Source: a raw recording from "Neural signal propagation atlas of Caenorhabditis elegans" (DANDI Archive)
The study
The authors stimulate single head neurons of immobilized, awake C. elegans one at a time with a cell-sized two-photon spot, usually about every 30 s, while imaging calcium across the head. They ask how activity passes from each neuron to the others and how this compares with the anatomical wiring.

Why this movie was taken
It is one excerpt of many recordings collected to build the atlas, not chosen for its content. Worm 23 is an L4 larva, wild-type background (strain AML462), with nuclear GCaMP6s and the light-activated actuator GUR-3/PRDX-2 throughout its neurons. Left: fluorescence; small spots are neuronal nuclei, brighter with more calcium; much larger blobs are probably not neurons. Right: dF/F against the first 7 s, orange up, blue down, saturating at +/-100%, each frame averaged with the one before and dim pixels damped. Movement gives paired orange and blue edges. Stimulus times and targets are unavailable and no aim ring is drawn; a brief flash could be laser artefact. Each frame is a maximum projection of one depth sweep of about 25 planes, 2 volumes/s, 0 to 58.49 s, so depth is lost and nuclei can overlap. No motion or bleaching correction; scale not recorded; orientation may be rotated or mirrored. No neurons are named.

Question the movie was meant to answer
Which head neurons, if any, change their calcium during the clip, when, and in which direction?

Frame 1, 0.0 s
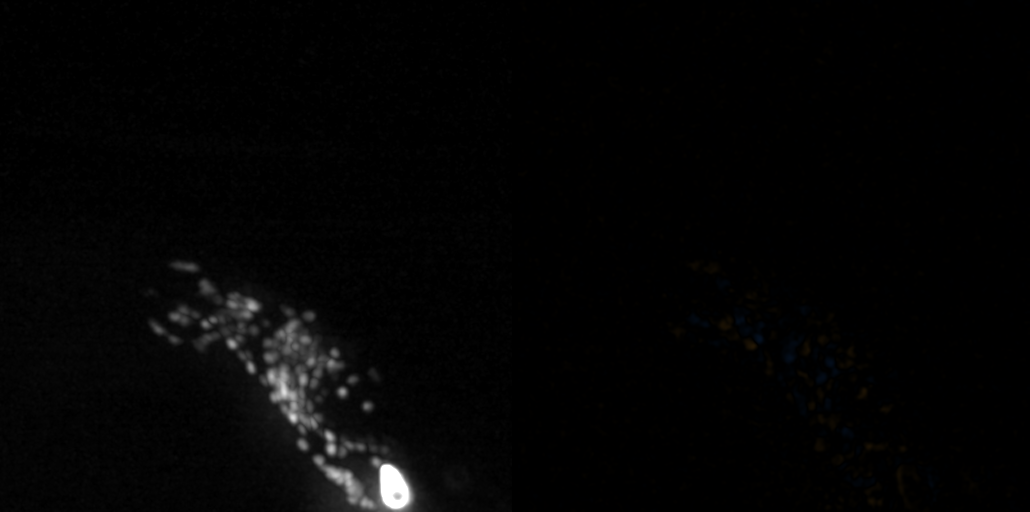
The head ganglia of an awake, immobilized L4 worm are near their baseline, with no neuron strongly active relative to it. Each small spot is a neuronal nucleus whose GCaMP6s reports calcium. The sparser group at one end is probably the anterior ganglion near the nose. The dense group behind it probably holds the ganglia around the nerve ring, where most head synapses are made, and the chain trailing toward the body may be the retrovesicular ganglion and ventral cord. The huge saturated body beside that chain is far too large to be a neuronal nucleus, and is perhaps a coelomocyte.

Worm neurons mostly signal with graded voltage changes. Depolarization opens calcium channels, and chemical synapses, gap junctions and released peptides carry the effect onward. GUR-3/PRDX-2 lets focused light excite one chosen neuron, so the experiment can ask which others then rise or fall. Nuclear calcium follows these events with some lag.

Resting brightness varies between nuclei, but this partly reflects expression and overlap in depth, so it does not rank their activity. Faint rises and falls are scattered through the dense ganglia, without a dominant cell. Because this frame belongs to its own 7 s reference, they could be small spontaneous fluctuations, slight movement or noise.

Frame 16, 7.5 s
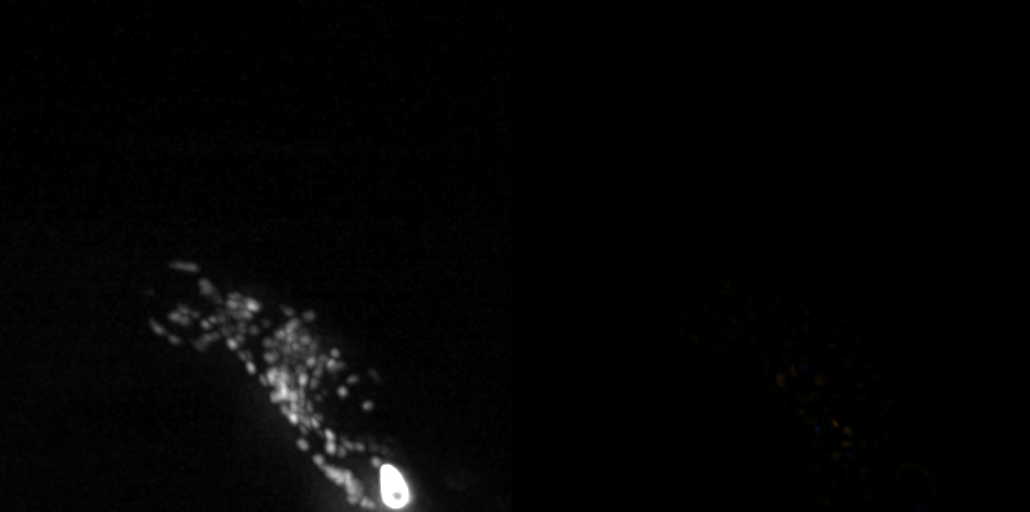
The head neurons stay close to their baseline for these 7.5 s, and no neuron makes an abrupt or large calcium change. The weak mixed rises and falls at the start fade within a couple of seconds, and most later ones appear in different nuclei and also fade, which favours slight movement or noise over signalling. Two slow drifts may be real: by 7.5 s one nucleus deep in the dense ganglia has lost roughly 15% of its signal, and an elongated nucleus at the ganglion edge has gained about as much. The other faint rises, in the rear of the dense ganglia and at the start of the trailing chain, are no larger than the earlier flicker.

Quiet here means unchanging, not silent. Many worm neurons hold graded, steady potentials, so a cell with constantly high calcium would be absorbed into the reference. In other immobilized worms, groups of interneurons and motor neurons switch together between low and high states [PMC7014571], and no such switch occurs here. No laser glow crosses the field, so probably no stimulation fell within this interval and the two drifts are spontaneous.

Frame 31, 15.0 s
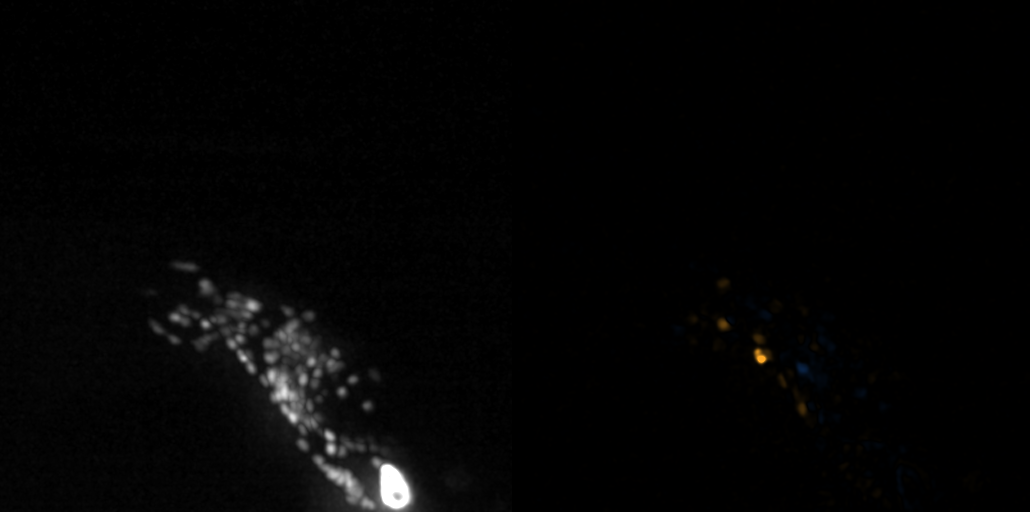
One neuron is now strongly excited, most likely by the stimulating laser. At 10.0–10.5 s a brief irregular glow wider than one nucleus appears at the edge of the front part of the dense ganglia while the light level rises across the whole field. In other recordings of this study the logged two-photon pulses give this same signature, so this is very probably a pulse and the glow itself is light rather than calcium. From about 13 s a compact nucleus touching that site brightens, reaching nearly three times baseline by 15 s. A delay of 2–4 s before a clear rise is common in aimed-at neurons in those recordings, fitting the slow GUR-3/PRDX-2 actuator, so this cell is probably the target or its immediate neighbour. A nucleus beside it, two farther forward and one farther back rise more weakly from about 12–14 s and could be receiving its output.

Not everything follows the pulse. The deep nucleus in the dense ganglia was already falling before 10 s and is about 45% down by 15 s. The elongated nucleus was also rising beforehand; it peaks near 12 s and is declining by 15 s. Falling calcium probably reflects hyperpolarization or lost excitatory input.

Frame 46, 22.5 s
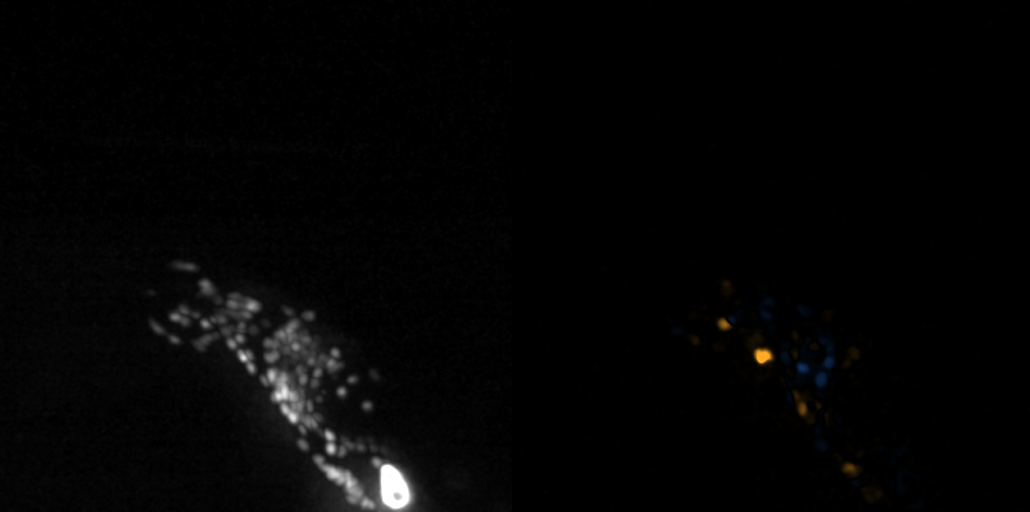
The head network has moved into a sustained, divided pattern, with some neurons held up and others driven down. The strongest riser climbs to almost four times baseline by 17–20 s and has barely fallen by 22.5 s. GCaMP6s fades within seconds once calcium falls, so a signal this long after the half-second pulse suggests continued calcium entry, perhaps from a lasting depolarization of a stimulated cell. Its lobed shape includes an overlapping neighbour that climbs later, to about three times baseline at 22 s. The compact forward neuron instead peaks around 16–19 s and roughly halves by 22.5 s. A nucleus at the rear of the dense ganglia peaks near 20 s, about 75–80% up. These share the leader's onset but not its duration.

Deeper in the dense ganglia, the drop spreads from one nucleus to two neighbours from about 15–17 s, each around 40% down by 22.5 s. Bleaching should not pick out these cells while the typical nucleus stays unchanged; inhibition or lost excitation is more likely. From about 17–18 s a neuron in the trailing chain ramps slowly upward, as the two neighbours fall. This could be slow relay, peptide signalling or a spontaneous change of network state.

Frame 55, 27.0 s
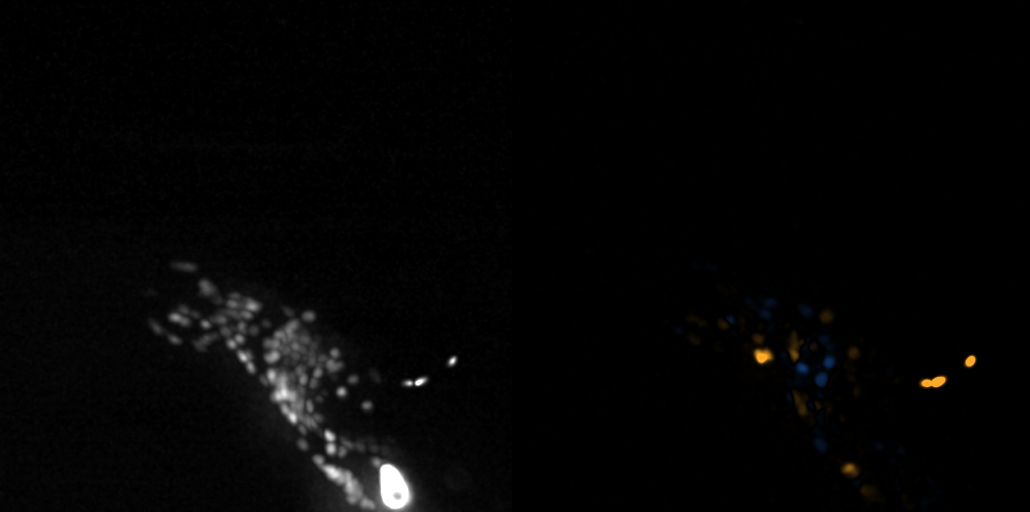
The divided state persists, but its members are separating: the forward neuron falls most of the way to baseline by 27 s and the rear nucleus of the dense ganglia halves, while the strongest riser stays more than three times its baseline. It is already declining slowly, which the display limit hides. Its calcium entry therefore outlasts whatever excited the other two, as expected if it was driven directly and they only received a transient input, though that is a guess. The deeper group is still falling, with its two later members now about 50% down, consistent with continued inhibition or lost excitation. The chain neuron has risen to about 50–60% up, strongest around 25–26 s. One nucleus at the edge of the dense ganglia becomes modestly brighter from about 24–25 s, perhaps a weak late recruit. An irregular rise beside the low group is too ill-defined to assign to a cell.

Three intense spots appear at 27 s outside the ganglia, where no resting nuclei were visible. They are probably not neurons responding. The field as a whole does not brighten as it did at 10 s, so a moving fluorescent particle caught in several planes fits better than a stimulus pulse.

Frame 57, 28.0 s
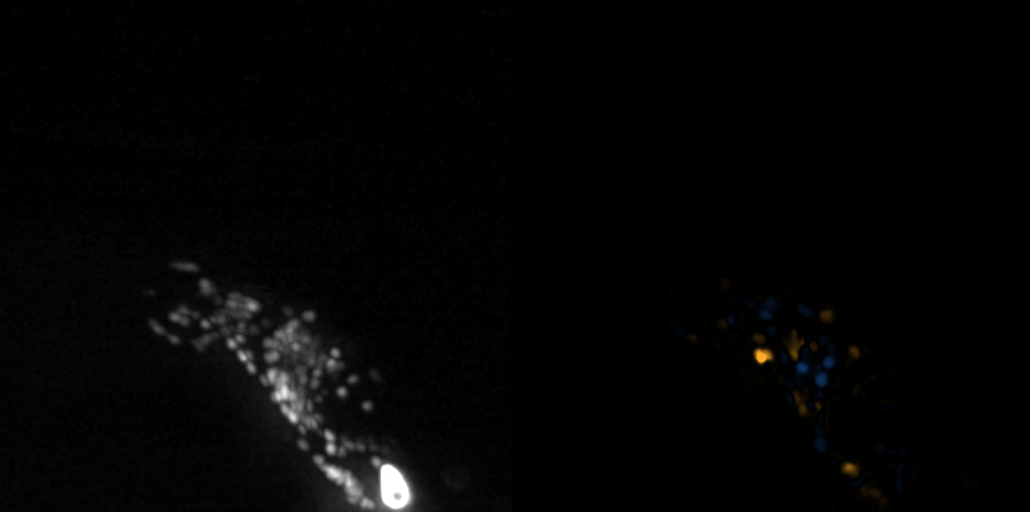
The head network holds its divided state, with no neuron clearly joining or leaving it. The strongest riser stays beyond the display limit, the chain neuron remains up and the deeper group remains low, so whatever maintains these opposite calcium levels is steady over this second. Weak rises among the anterior nuclei at 27.5 s have mostly faded by 28 s, no more than the earlier flicker.

The three spots outside the ganglia last for a single volume: they are already gone from the fluorescence at 27.5 s, and their brief persistence in dF/F comes from averaging with the previous frame. GCaMP6s releases calcium too slowly for a neuron to flash this strongly and vanish within half a second. Nor do they look like a stimulus: the pulse near 10 s raised the light level across the whole field, and nothing of the kind accompanies them. A drifting fluorescent particle is the better reading, so later changes should not be timed from 27 s.

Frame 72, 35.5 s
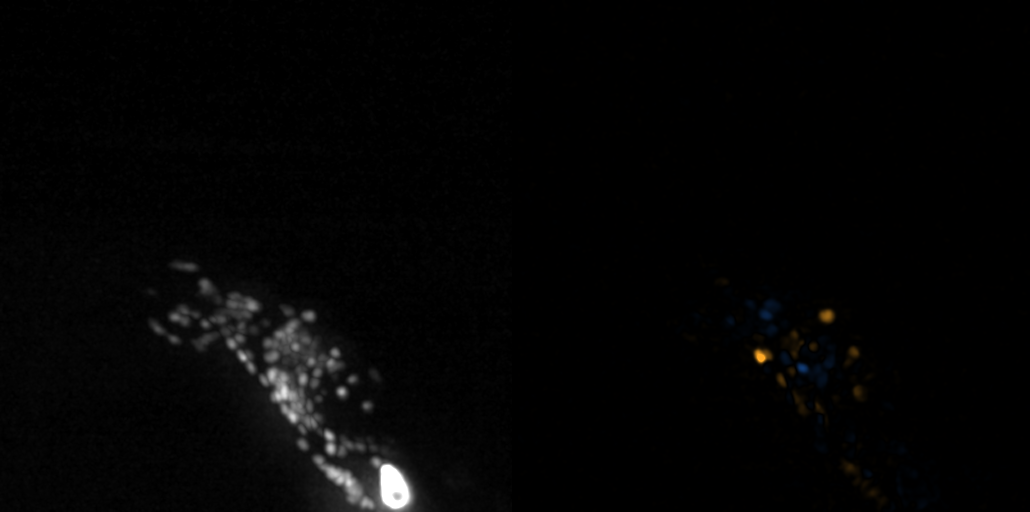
The divided state is partly relaxing, and the chain neuron and part of the low group relax together. The rearmost low neuron recovers from about 50% to 20% below baseline, roughly half of that around 29–30.5 s, and the low neuron beside it follows more gradually to about 25% below by 35.5 s. Over the same interval the chain neuron falls from about 50% to 20% above baseline. The first cell to dim, just ahead of them, stays about 65% down, so the low cells do not share one uniform inhibitory drive. In other immobilized worms, neurons linked to forward and reverse movement alternate in this opposed way, with some motor neurons of the retrovesicular ganglion rising slowly when the reverse neuron AVA falls [PMC7014571]. These cells may be such opponents, though none is identified.

The nucleus at the edge of the dense ganglia doubles its brightness by about 30.5–35.5 s, so it is a sustained recruit. An isolated nucleus farther back rises unevenly from about 30.5 s and is some 30–45% up at 33–35.5 s. The strongest riser is still about three times baseline.

No laser glow appears in this interval, so these staggered changes probably reflect the network's own dynamics.

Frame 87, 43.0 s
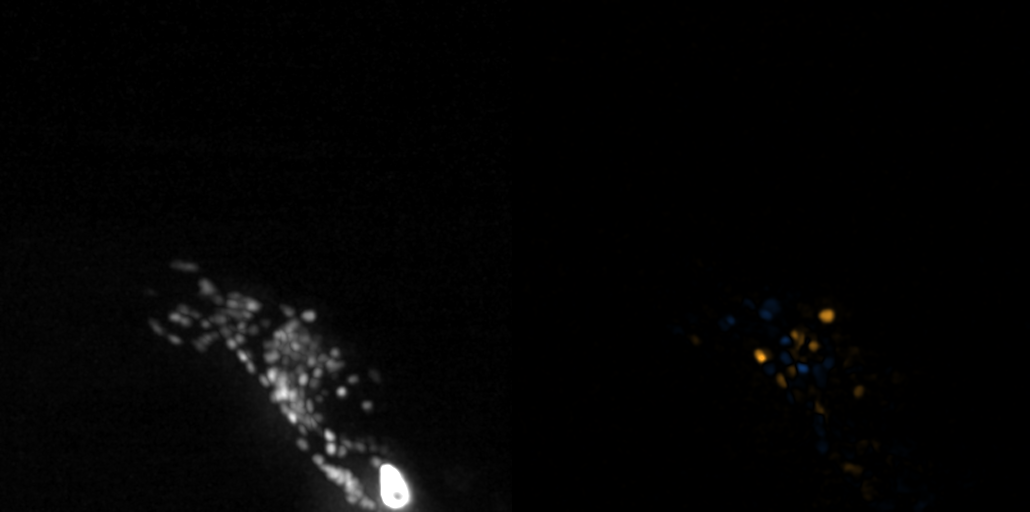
A second laser pulse probably reaches the head at 41.0–41.5 s, about 31 s after the first. The light level again rises across the field, with an intense local glow on a small nucleus at the front of the dense ganglia. By the next volumes that nucleus is nearly 60% below baseline and stays there to 43 s. A loss this fast, confined to the lit cell, is more likely laser bleaching of its GCaMP6s than inhibition, because calcium-bound GCaMP6s cannot dim so quickly. A compact nucleus just behind it, already about 40% up, rises to some 70% by 42 s, perhaps an early recruit.

Before the pulse the network was mostly steady. The strongest riser was still nearly three times baseline, sliding only slowly, and drops a little faster after 41.5 s. The ganglion-edge recruit and the first deep neuron to dim hold their levels, and its two low companions remain only partly low. The elongated nucleus that rose at 9–12 s climbs again from about 38 s, reaching 80% up by 42 s, so it began before this pulse. The isolated neuron farther back peaks near 36.5 s and then fluctuates without returning to baseline; the one behind it only flickers. The chain neuron is nearly back to baseline.

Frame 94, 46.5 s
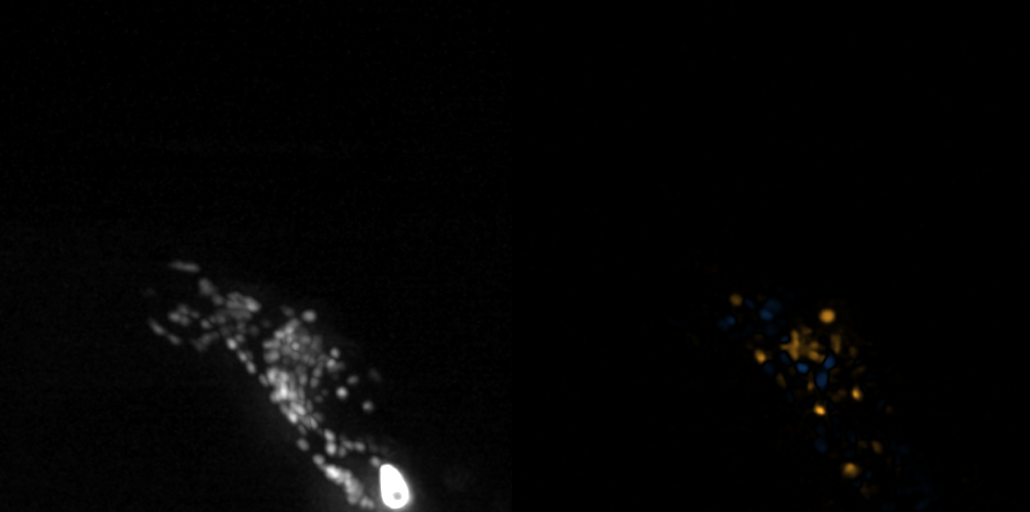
The network is rearranging within a few seconds of the 41 s pulse. Deep in the dense ganglia a compact rear nucleus climbs from about 43.5 s and more than doubles by 45 s. The chain neuron rises again from about 44 s, reaching 50% up, while the two low neurons that had partly recovered dim again, to about 40% below baseline. This is the same opposition as before: chain up, low pair down. A dim anterior nucleus rises from about 45 s and is some 80% up by 46.5 s. The delays of 2–5 s would suit a driven neuron relaying onward, but the chain and low pair made the same swing once before, so the pulse may have triggered it or merely coincided.

The strongest riser, drifting down slowly until now, loses calcium faster, from about 160% above baseline at 43 s to 105% at 46.5 s. The ganglion-edge recruit stays high, so the two end independently. The patch beside the lit nucleus broadens over several nuclei, its front edge rising from about 45 s; the lit nucleus itself is recovering slowly. Slight deformation contributes elsewhere: the isolated neuron farther back shifts a little at 45–46 s, giving it a brief dim edge.

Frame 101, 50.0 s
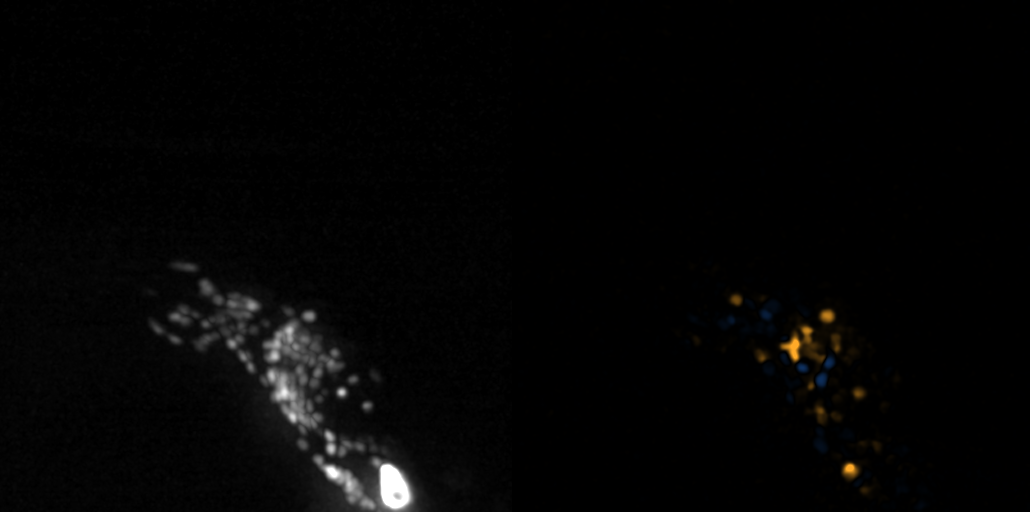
Excitation is shifting between neurons: two sites at the front of the dense ganglia and the chain gain calcium while earlier active cells lose it. The front edge of the diffuse patch, right beside the nucleus lit at 41 s, climbs steeply to about three times baseline by 49 s, and a pair of nuclei just ahead is also rising, 65–100% up by 50 s. The lobed shape probably combines several touching nuclei. The lit nucleus is recovering at the same time and may be part of the cluster, so the cluster could include the stimulated cell and its neighbours. The chain neuron climbs steadily to about 85% up by 50 s, its second active episode, as the two low neurons deepen to about 50% below baseline.

The compact rear nucleus falls to about half its peak by 50 s, fitting a brief bout of calcium entry followed by clearance and slow GCaMP6s decay. The elongated edge nucleus also returns to baseline. The former strongest riser is now only about 70% up, whereas the ganglion-edge recruit stays up.

These changes begin several seconds after the pulse, late enough for network relay or peptides, but a single trial cannot show that the pulse caused them. Small paired edges near the chain at 49 s suggest slight movement there.

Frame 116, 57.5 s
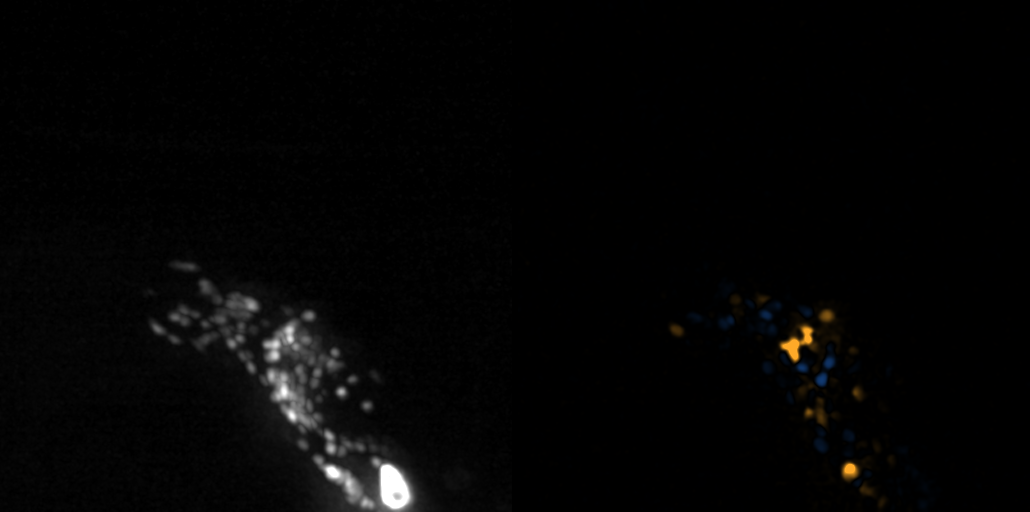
Excitation consolidates at the front of the dense ganglia. The lobed cluster holds at more than three times baseline, and the pair of lobes just ahead, already rising at 50 s, more than doubles by 52.5 s; both then hold to 57.5 s, so calcium entry is probably sustained in several neurons. Gap junctions or shared input could link them, but this is a guess. Low neurons beside them keep their positions and sink to about 60% below baseline, which argues against tissue movement.

The chain neuron stays high, but it is at the recording's brightness ceiling, so a true plateau cannot be told from a continued rise. Its opposition to the low neurons has now lasted over 10 s. Two nuclei at the rear of the dense ganglia rise by about 50% between 51 and 57.5 s, late recruits near the cell that fired briefly at 44–47 s. The anterior nucleus falls from about twice baseline to some 45% up, and the ganglion-edge recruit weakens a little, within its usual fluctuation. The former strongest riser is back to baseline. A neuron far forward near the nose rises from about 52 s to 50% up at 57.5 s. No new laser glow appears, so these late changes are either spontaneous or slow consequences of the pulse at 41 s.

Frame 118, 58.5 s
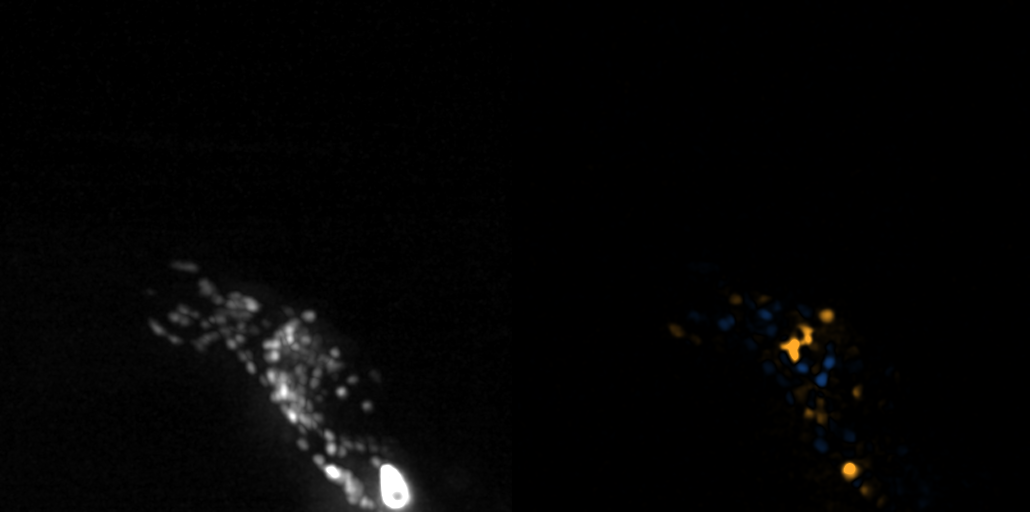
The head network ends the clip in its late divided state, with no neuron clearly switching over this last second. Both front groups of the dense ganglia stay beyond the display limit, and their fluorescence resolves into several adjoining bright nuclei, which supports sustained calcium entry in more than one neuron. The chain neuron also stays at its ceiling, while the neurons just behind the front groups stay low. The ganglion-edge recruit looks slightly stronger again, and the neuron near the nose slightly weaker but still about 40% up; both changes are within their usual fluctuation.

Over the clip, neurons rose and fell on separate schedules, and the most active cells at the end are not those that led at 15–40 s. Each change of leader followed a probable laser pulse, at 10 and 41 s, and began at or beside the lit site. That favours a driven contribution to both. Other cells changed before or between the pulses, so part of the activity is the network's own.

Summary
Worm head neurons signal mainly through graded voltage changes, passed on by chemical synapses, gap junctions and peptides; nuclear GCaMP6s reports the resulting calcium with some lag. The network stayed near baseline at first, with one deep neuron drifting down and an elongated edge neuron drifting up. At 10.0–10.5 s the whole field brightened with a local glow, very probably a two-photon pulse. From 13 s a neuron touching the glow rose to almost four times baseline by 17–20 s, then declined slowly. A forward and a rear neuron rose with it but fell back sooner. A chain neuron ramped up from 17–18 s while two deep neurons fell; all three relaxed from about 29 s. A ganglion-edge neuron rose from 24–25 s without a pulse.

At 41.0–41.5 s a second glow lit a nucleus at the front of the dense ganglia, which then dimmed by nearly 60%, probably bleached, and recovered by about 51 s. A rear nucleus rose from 43.5 s, the chain neuron rose again from 44 s, and a cluster beside the lit nucleus climbed from 45 s to more than three times baseline. The first leader fell to baseline by 57 s. The network thus passed from one mixed pattern of high and low neurons to another.

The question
The movie answers this largely. Several neurons clearly change calcium, in both directions. The 22.5 s frame shows the leading riser and the lowered deep group. At 35.5 s the leader and the ganglion-edge recruit are up, while the chain neuron has faded. At 46.5 s the leader is weakening, and the compact rear nucleus and chain neuron are up. At 58.5 s the front cluster and chain neuron dominate, with low neurons between. The 0.0 s frame shows only weak mixed flicker.

The cells cannot be named, and overlap in depth hides how many neurons form the front cluster. The two glows match logged pulses in other recordings of this study in their field-wide brightening, and they are 31 s apart, as expected. The first leader was therefore probably driven directly; the spread to other cells could be driven or coincident, with one trial each. The spots at 27 s lack that field glow and are probably not a stimulus.

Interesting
1. The chain neuron is up at about 18–35 s and again from 44 s, and two deep neurons move the opposite way throughout (correlations about −0.8 and −0.9). In other immobilized worms, forward- and reverse-linked neurons alternate, and some retrovesicular motor neurons rise slowly when AVA falls [PMC7014571], so these may be opposing command states. The opposition is clear, but there are only two episodes and the identities are a guess. Test: identify them with NeuroPAL, record long unstimulated stretches, then silence one.

2. A half-second pulse is followed by about 40 s of raised calcium in the first leader, falling slowly and then faster after the second pulse. The driven cell may stay depolarized, the actuator may stay active, or network feedback may hold it. The time course is clear; the mechanism is a guess. Test: record voltage, and repeat in *unc-13* mutants, in which synaptic release is strongly reduced.

3. The front cluster rises beside the second lit nucleus as the first leader falls, at 42–49 s. This may be a driven response with inhibition of the old leader, or coincidence; confidence is low. Test: stimulate each site repeatedly, with and without recent stimulation of the other, and look for a consistent fall.

